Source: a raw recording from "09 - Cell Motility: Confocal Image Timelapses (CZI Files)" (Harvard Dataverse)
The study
Live cells carrying a constitutive red fluorescent reporter were imaged hourly in hydrogels (3D culture inferred) to track motility. Conditions are Control, Stiff and CondMed (inferred: untreated, stiffened gel, conditioned medium), each with three gels and three fields per gel, in four sessions. Species, cell type and gel composition are not stated.

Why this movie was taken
It is one routine field of that collection (Control, gel 2, field 1), not chosen for an event. Confocal, 10x/0.30; both panels show the same 639 µm field, 1.07 µm/pixel. Left, grey: red reporter, maximum projection of 27 planes (nominal step 5.67 µm). Right: the same signal in red over brightfield, middle plane only, used by the authors to track gel drift. Ten frames, 1 h apart, labelled hours 15-24; what hour 0 marks is unknown. Projection hides depth; the brightest parts saturate; contrast is fixed for the movie. Drift in xy and focus is uncorrected, so motion shared by the whole field is gel or stage drift, and brightness can change as cells enter or leave the imaged depth. Brightfield objects without red may lie outside that depth. Large round outlines are unidentified.

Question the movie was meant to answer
Do the red-reporter cells move or change shape relative to the gel over these hours, and if so, how?

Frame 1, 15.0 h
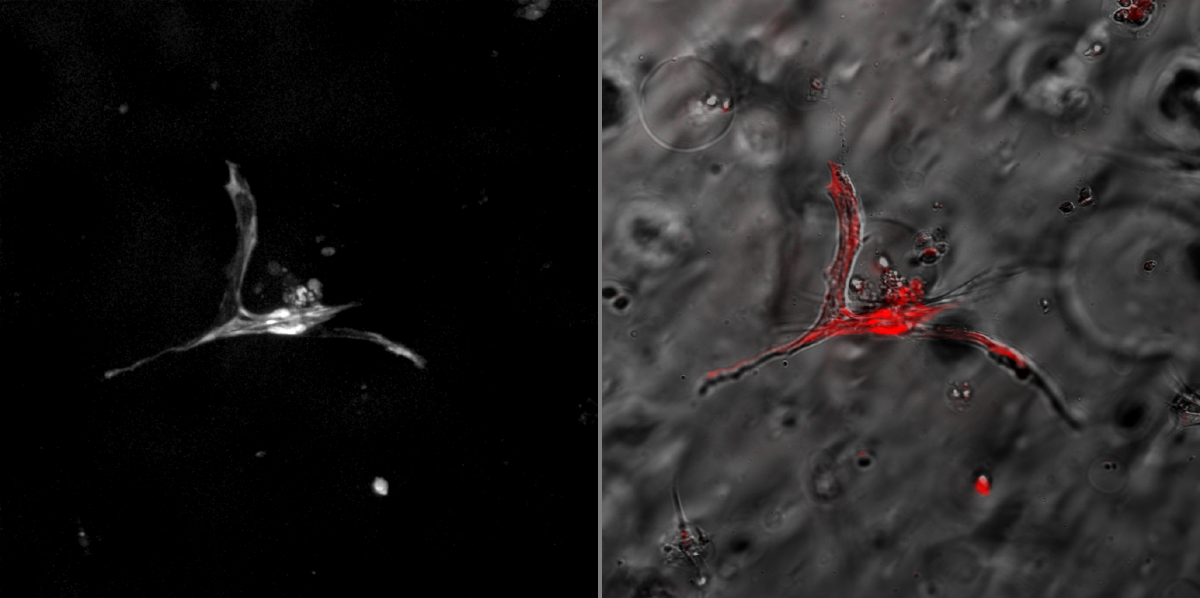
The system is a small group of cells living inside a hydrogel and made visible by a constitutive red reporter, which shows where cell material lies rather than which pathway is active. In other 3D cultures, a spread cell extends protrusions, grips the matrix through adhesions, pulls with actomyosin, and advances if its rear lets go. A dense gel can obstruct this unless the cell degrades, deforms or squeezes through it. Hourly imaging in this untreated gel asks which of these steps produce net movement, and a single frame cannot tell us.

At 15 h the main structure is already well spread and strongly polarised, so adhesion and elongation came before the movie. Three long arms leave a bright, thick centre and span roughly 340 µm. That is large for one cell, so it is probably several overlapping cells; the broad, dimmer arm could be a separate one. The brightfield outline of one arm continues beyond its detectable reporter, perhaps a very thin or dim extension, or a neighbour.

Round, granular bodies beside the centre resemble dying cells or fragments, though rounded living cells remain possible. A compact bright cell nearby has no visible arms, so spreading differs among cells.

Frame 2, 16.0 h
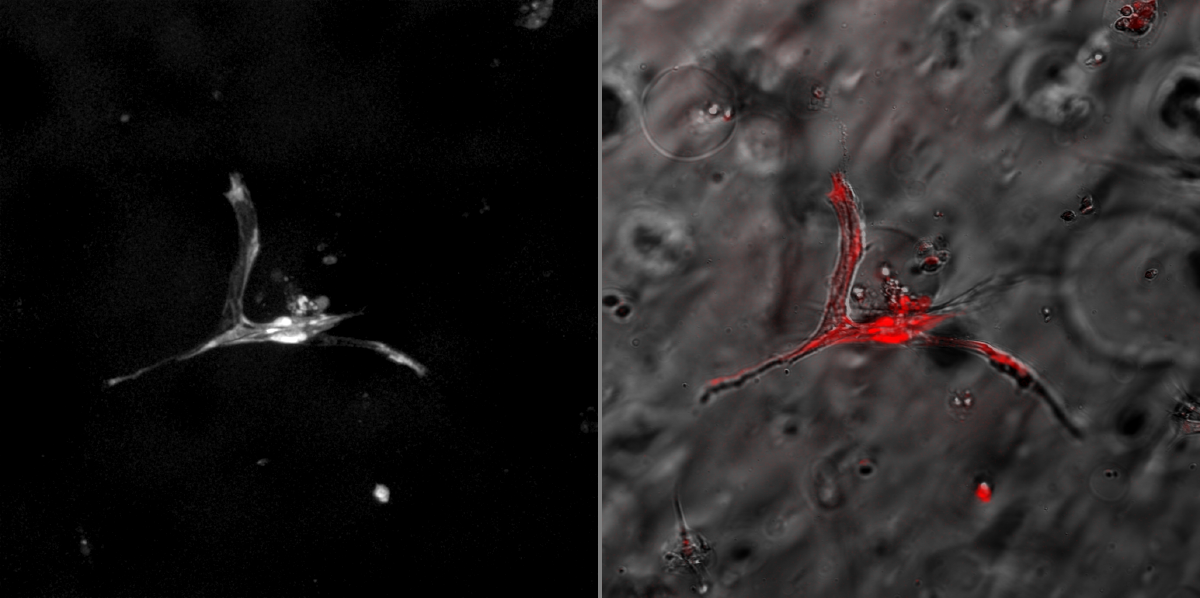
The spread cells hold their grip on the gel and make only local adjustments. The whole field moves downward by roughly 9 µm, shared by the isolated compact cell and the gel-embedded debris, so this is gel or stage drift. With that removed, both lower arms keep their ends in place to within a few micrometres, consistent with lasting adhesions and no net travel.

Among the cells, the clearest remodelling is at the free end of the broad arm: its tapered spike has become a blunter, ragged edge, pulled back only about 4 µm, while a small side spike persists. Probably protrusions there are turning over under contractile tension. A beaded line in the gel beyond this tip stays put; it could be membrane left by an earlier retraction, though that was not seen.

One rounded body beside the centre moves more than any arm, about 12 µm relative to the gel, to rest lower against its granular neighbours. It has probably come loose or is only weakly held, whether alive or dead. The compact cell still has not spread.

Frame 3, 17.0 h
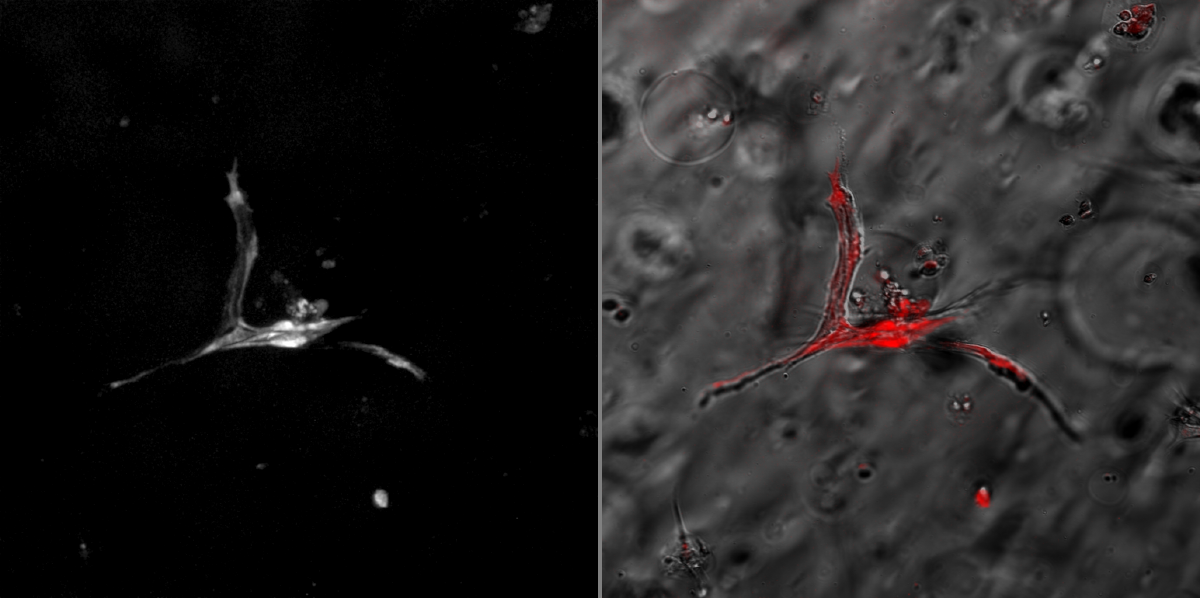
The broad arm re-extends. Its blunt end has put out a slender, tapered spike that reaches roughly 20 µm farther into the gel once the small shared downward drift is removed. Just behind the spike, the bright node with its side projection stays in place, so this is new protrusion ahead of a held region rather than the whole arm sliding forward. This supports the idea of protrusion turnover at 16 h and shows that the slight retraction did not continue. Actin-driven extension is likely, though a constitutive reporter cannot show it.

The spike grows alongside the beaded line, so the cell may be following a path of low resistance or adhesive residue, or the line may simply lie close by.

The left arm starts to draw in. Its reporter end lies about 4 µm closer to the centre, and in brightfield the arm narrows just inside its blurred outer end, which stays where it was. The reporter is projected through depth, so simple tilt would not readily shorten it. The right arm holds. The central lobes look more streaked and less separate, and the group probes without net travel.

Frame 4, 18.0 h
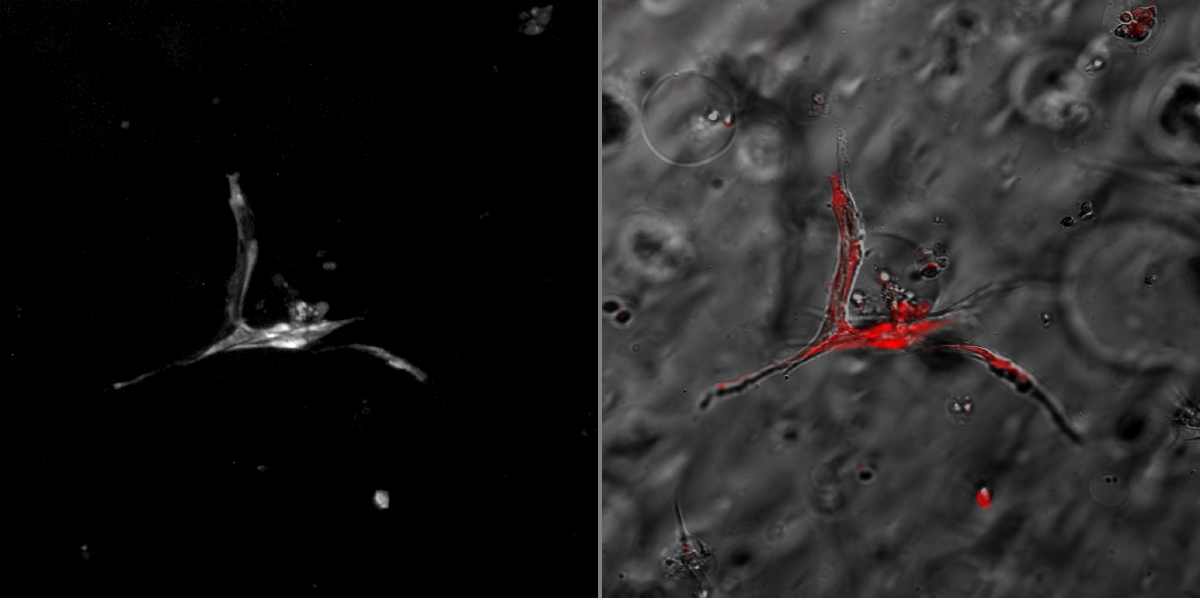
The broad arm keeps growing outward as a thin process even though its reporter-filled tip draws back. With the small drift removed, the reporter tip has lost its spike, withdrawing about 15 µm to end in a small fork. In brightfield, however, a pale process with a distinct side edge now runs past the fork and over the beaded line, its front roughly 25 µm beyond the end of the 17 h spike. The spike therefore probably lengthened and flattened until too little cytoplasm remained for the reporter to show, helped by a modest dimming of the whole field; a poorly labelled neighbour is the alternative. The beads were there before this growth, so the process is following an existing line in the gel.

The bright node behind the fork holds its place but loses its side projection, and the inner streak ends 5-10 µm closer to the centre, so the arm's contents shift behind the advancing edge.

The left arm's reporter end recedes another 3 µm or so, and a pale gap separates its body from the stationary outer end. Its fainter middle is at least partly the shared dimming. The right arm and compact cell are unchanged.

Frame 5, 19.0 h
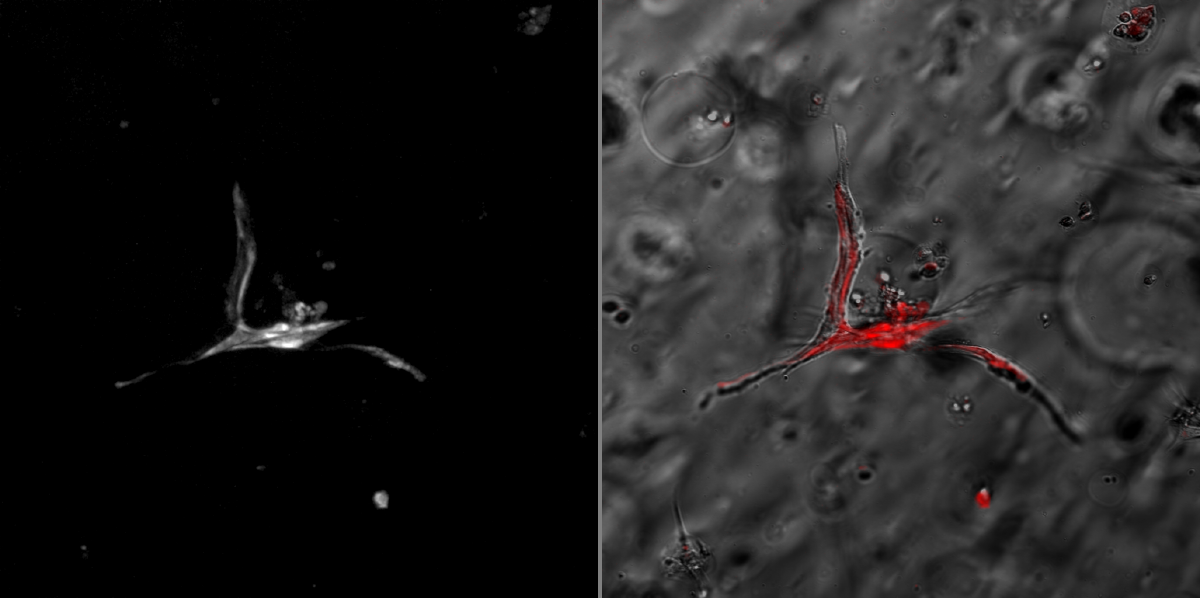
The broad arm's two parts move in opposite directions: its thin outer process advances while its cytoplasm-rich part withdraws. Drift is negligible. In brightfield, the process front lies a further 10-15 µm out and has become a sharply edged tongue, about 10 µm wide, where the beads lay. Membrane residue or an emptied channel would not be expected to grow over successive hours, so a living process with little detectable reporter is the better reading.

Behind it, the reporter's fork has gone, leaving a single taper about 8 µm shorter. The outer part of the arm loses more than half its reporter signal, well beyond the shared dimming, while the inner streak becomes brighter and longer toward the base. Probably cytoplasm flowed inward from the node, or a separate overlapping cell drew its own process back while another advanced.

The left arm's reporter end moves inward by another 3 µm or so, continuing its slow withdrawal. The right arm's outer part holds. The group's centre stays fixed in the gel, so protrusion and retraction are occurring together without net travel.

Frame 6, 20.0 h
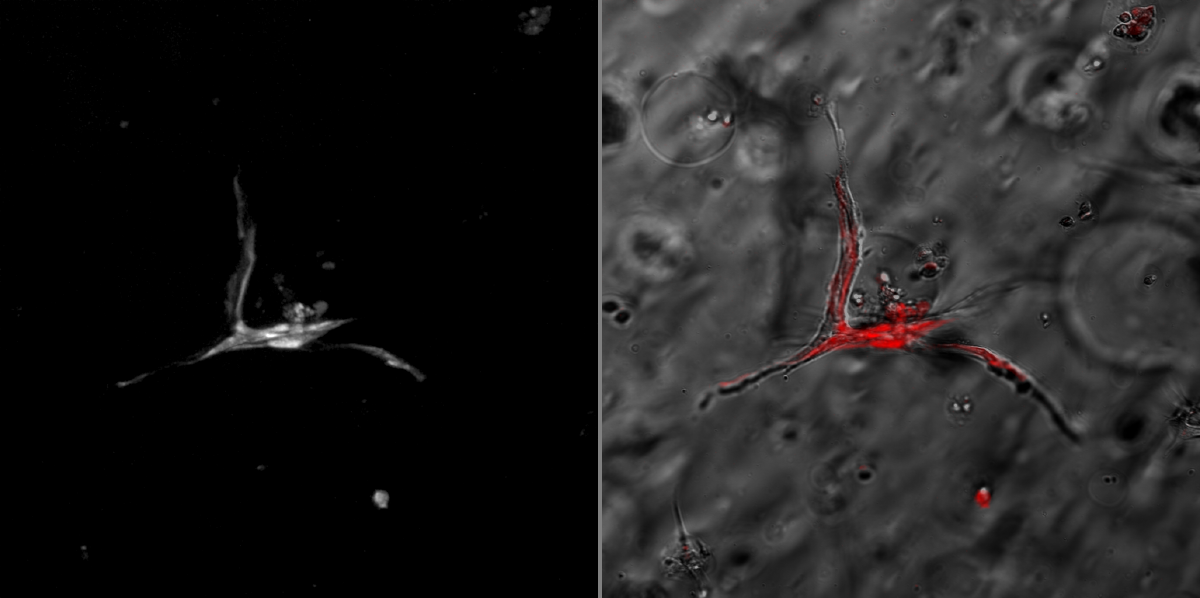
The broad arm extends for a third hour beyond its spike, and its reporter-filled part now joins in. Drift is negligible, yet the reporter tip lies roughly 15 µm farther out as a slender, dim taper. The arm has also narrowed, and its outer strand meets the inner bright streak across a dimmer notch. Probably existing cytoplasm is being drawn into a thinner process, or two overlapping processes are sliding or thinning where they meet.

Ahead of the reporter, the brightfield process reaches about 24 µm farther and its front has narrowed from a tongue to a strand with a small knob at its tip. Since the 17 h spike it has gained roughly 65 µm, about 20 µm per hour, which fits active protrusion better than residue. It ends beside a gel-embedded fragment, perhaps a foothold, though contact cannot be established here.

The left arm's reporter end creeps inward by about 2 µm more, and its outer brightfield end remains behind across a widening gap. The right arm and the centre hold position, so the group still makes no net advance.

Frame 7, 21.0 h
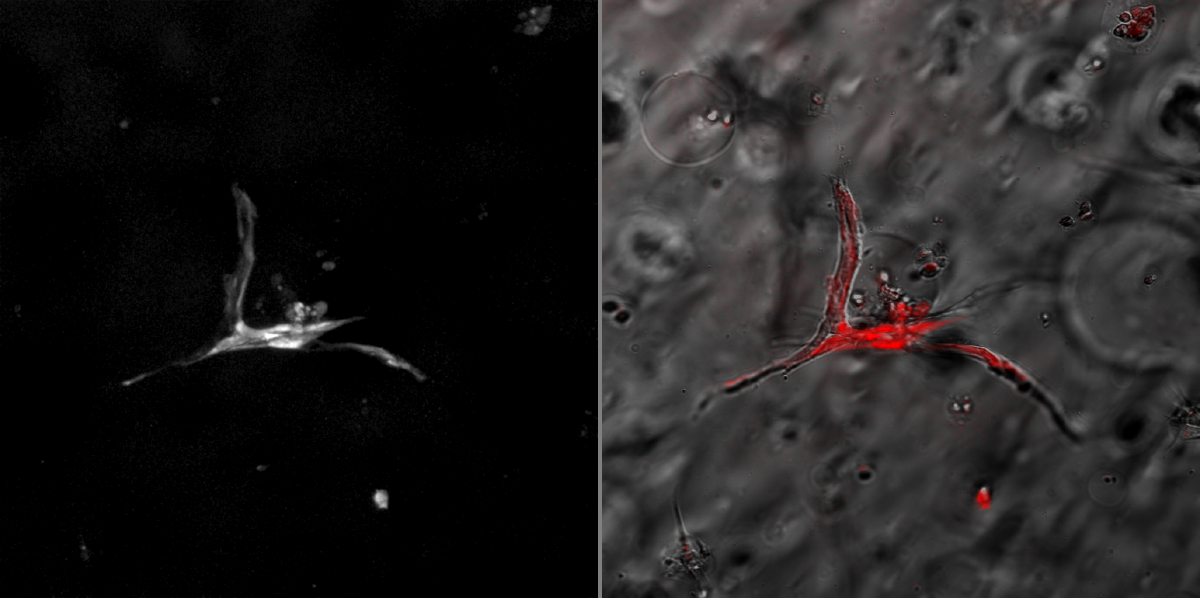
The broad arm lets go at its far end and pulls back. The thin process beyond its reporter has vanished from brightfield, moving the outline's end roughly 80 µm closer to the group, the largest change so far. The compact cell and the fragments stay put, including one beside the former tip that remains sharp, so neither drift nor a focus shift explains the loss well. Probably its distal adhesions failed under actomyosin tension, though it could have broken off. A few beads remain where the process ran, some at sites they occupied before it grew, whereas the outer bead cluster is largely gone. In other cells, retracting protrusions can leave membrane fibres that bear vesicles (PMC11081009), so residue and a living process can share one path.

The reporter tip has withdrawn about 15-20 µm, while the last stretch has widened and the dim notch has filled, as expected if cytoplasm flowed back into a shortening arm.

The left arm takes its largest inward step yet, about 5 µm, and its brightfield body shortens to match while the blurred outer end fades. The right arm and centre hold, so the group still does not advance.

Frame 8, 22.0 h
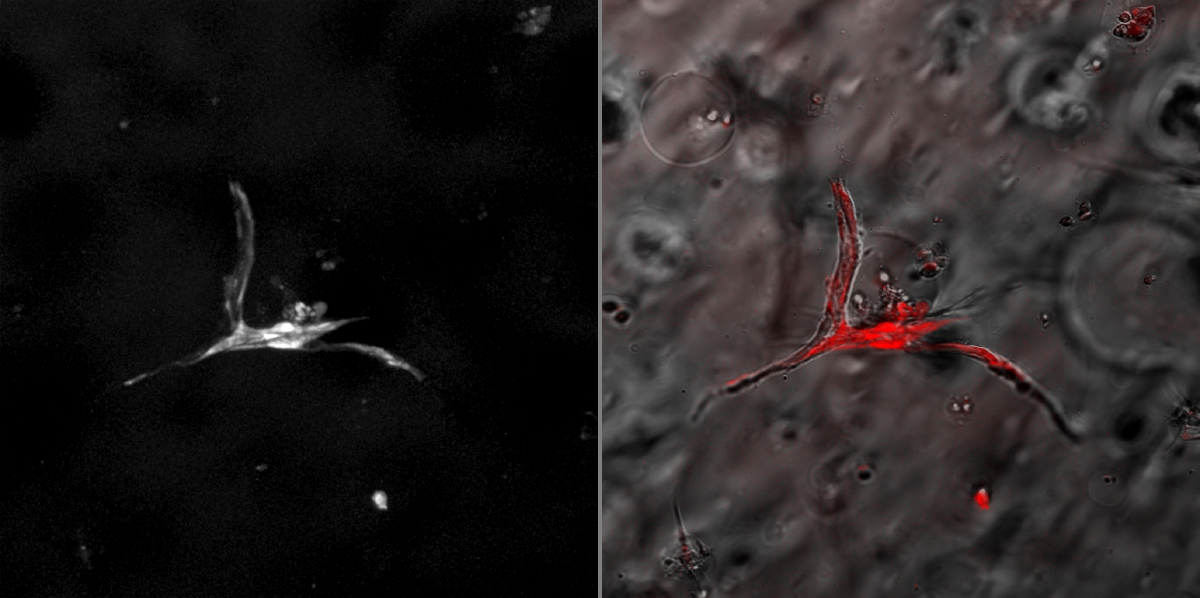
The broad arm pauses its withdrawal and tidies its shape. The compact cell and fragments stay fixed, and the reporter tip lies within a few micrometres of its 21 h position, so the arm did not collapse further after losing its thin outer process. Probably older adhesions nearer the group still hold it under tension. The widened bulge along its outer stretch has smoothed into a narrower, curved strand with a fainter strip beside it. Cytoplasm has probably redistributed along the arm, or overlapping processes have shifted.

At the arm's base the bright node has become less distinct and the strands are better separated. A rounded lobe, about 20 µm across, stands out again in the upper centre, where it was already clear at 15-16 h. With the whole field brighter this hour, it is weak evidence for a cell body rounding up.

The left arm continues to withdraw, its reporter end about 3 µm farther in. Its old outer end persists in brightfield but is now joined to the arm only by a pale, thin strand, as if the body retreats and leaves an attached remnant. The right arm and the group's centre remain anchored.

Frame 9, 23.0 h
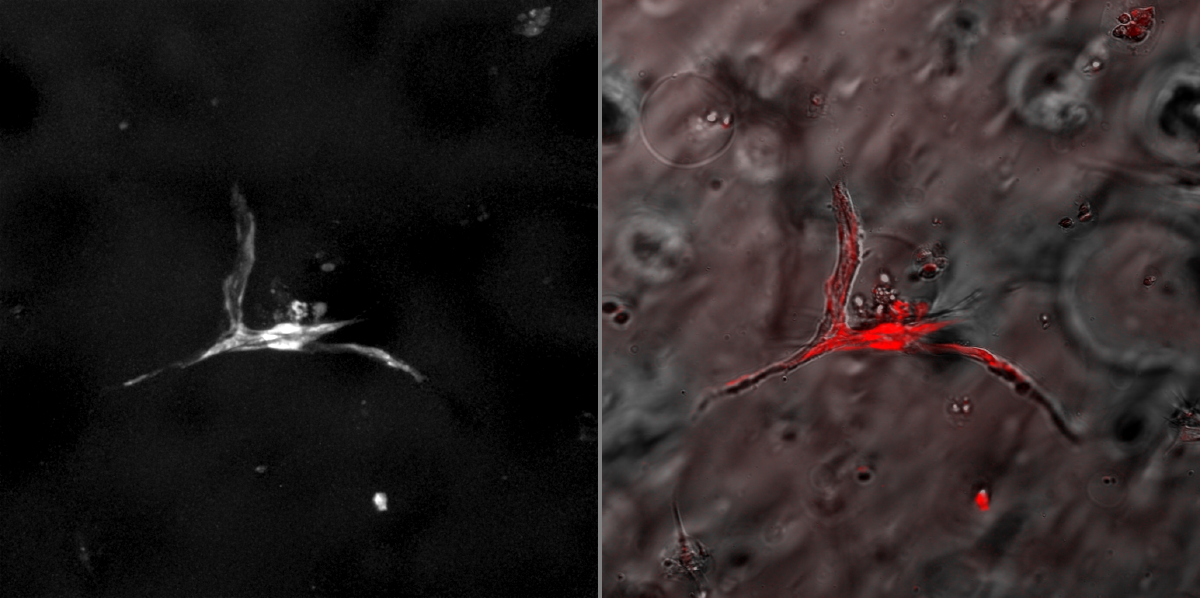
The broad arm keeps its length but redistributes along it. The compact cell and fragments move no more than a couple of micrometres, and the arm's faint reporter end stays near its 22 h position. However, the last 30 µm or so has dimmed although the field as a whole is brighter, and the bright curved strand now stops short of the end. Closer to the group, the arm is wider, with a fuller side strand near its base. Cytoplasm has probably drained inward while the membrane stays attached. Alternatively, the outer end may have flattened or overlapping processes may have slid apart.

The granular bodies beside the centre rearrange more than in most earlier hours: the bright granules shift and separate from the rounded body next to them, and the granular mass moves toward the broad arm, while nearby gel debris and focus stay unchanged. They are therefore loosely held, probably in a soft or fluid space, which does not settle whether any are alive.

The rounded lobe in the upper centre looks longer along the group's axis, though saturation blurs its limits. The left arm's withdrawal nearly stops this hour, and the right arm holds. The group continues to remodel without net travel.

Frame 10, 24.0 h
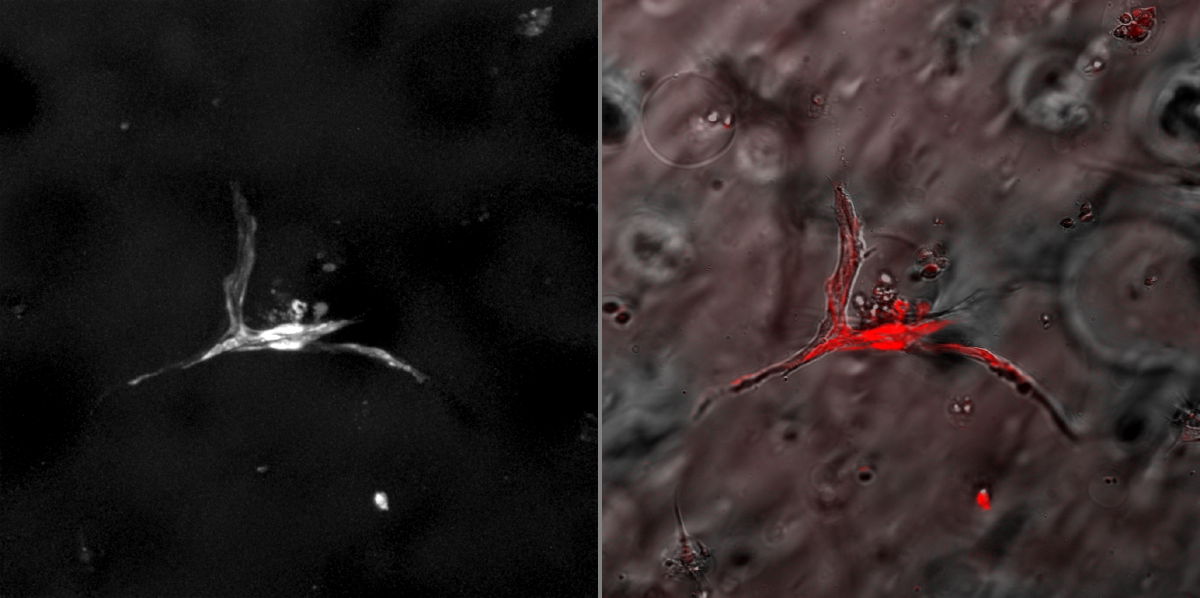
The broad arm holds its length rather than withdrawing further, so the dimming at 23 h has not led to collapse. With a shared shift of only a micrometre or so, its end stays within a few micrometres of its former place. Its outer and middle reporter is now dimmer and more even, while the edge facing the granular bodies is knobbier and its small side spike perhaps slightly longer. Probably cytoplasm is spreading along an anchored arm, although a depth change could contribute. A few beads stay fixed in the gel beyond the tip, along the path of the lost outer process, and no new process follows them.

The short pointed process shows no clear further loss; its faint tip is hard to separate from the brighter background, and a dim strand still continues beyond it in brightfield.

The left arm resumes its withdrawal, its reporter end and brightfield body both about 4 µm farther in. Over nine hours it has retracted roughly 25 µm, leaving its outer end behind as a thin, broken strand. The right arm holds, and the group's centre has not moved through the gel. Releasing one anchor slowly, and losing another protrusion abruptly, has therefore not produced travel, probably because the remaining attachments still hold.

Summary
In this untreated gel, a well-spread group, probably several overlapping cells, stays anchored while reshaping its arms. In other 3D cultures, cells move when protrusion, adhesion, actomyosin pulling and rear release act in sequence; here, visible protrusion and retraction never become advance. The broad arm puts out a spike of about 20 µm by 17 h. From 17 to 20 h a thin process carries on from there in brightfield, gaining roughly 65 µm along a pre-existing line of beads, even while the reporter-filled tip draws back at 18-19 h before tapering outward at 20 h. By 21 h the outer process is gone, an 80 µm loss within an hour, and the arm has shortened and thickened, probably because distal adhesions failed under tension. From 22 to 24 h the arm keeps its length while its outer part empties of reporter. Meanwhile the left arm withdraws slowly, about 25 µm in nine hours, in both reporter and brightfield, leaving a stationary outer remnant. The right arm holds. The compact cell never spreads.

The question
Partly answered. The group clearly changes shape but does not travel: relative to the gel, its centre stays within a micrometre or two from 15 to 24 h. The downward displacement, about 13 µm between 15 and 17 h and 15 µm by 18 h, is shared by the field and is drift. The broad arm's reporter tip ends only about 5-10 µm closer to the group despite its large excursion. Three other control fields from the same session look similar: spread cells alter their tips while their bodies mostly stay in place. Reporter brightness falls toward 20 h and then rises in all of these fields, so brightness changes shared by the field say nothing about expression. Movement in depth, individual cell boundaries and changes faster than an hour remain unresolved, and the cause of the anchoring was not tested.

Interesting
First, the broad arm's longest process carries little detectable reporter, so fluorescence alone reads its growth at 18-19 h as retraction. The extension, at about 20 µm per hour, and its loss are fairly certain; that it belongs to the labelled cell is likely but unproven. The beads precede it and some outlast it, so they may be residue from an earlier protrusion that marks a reusable path. A membrane dye imaged every few minutes would test this.

Second, the left arm retracts about ten times more slowly than the broad arm's outer process is lost. Slow withdrawal leaving a remnant suggests gradual release or tearing of old adhesions, whereas the abrupt loss suggests weak, young ones. In cancer cells in 3D matrix, rear retraction depends on RhoA signalling and actomyosin contractility (PMC6863396); whether that drives either event here is a guess. Labelled adhesions and myosin inhibition could separate the two.

Third, the granular bodies lie within a faint round outline that the broad arm partly borders, and they shift and rearrange while debris a few tens of micrometres away stays fixed. They may be dying cells or fragments loose in a soft or fluid-filled pocket, with the spread cells gripping its rim. Two other control fields also show granular bodies and cells beside round outlines. Viability and caspase dyes, with a labelled gel, would test it.

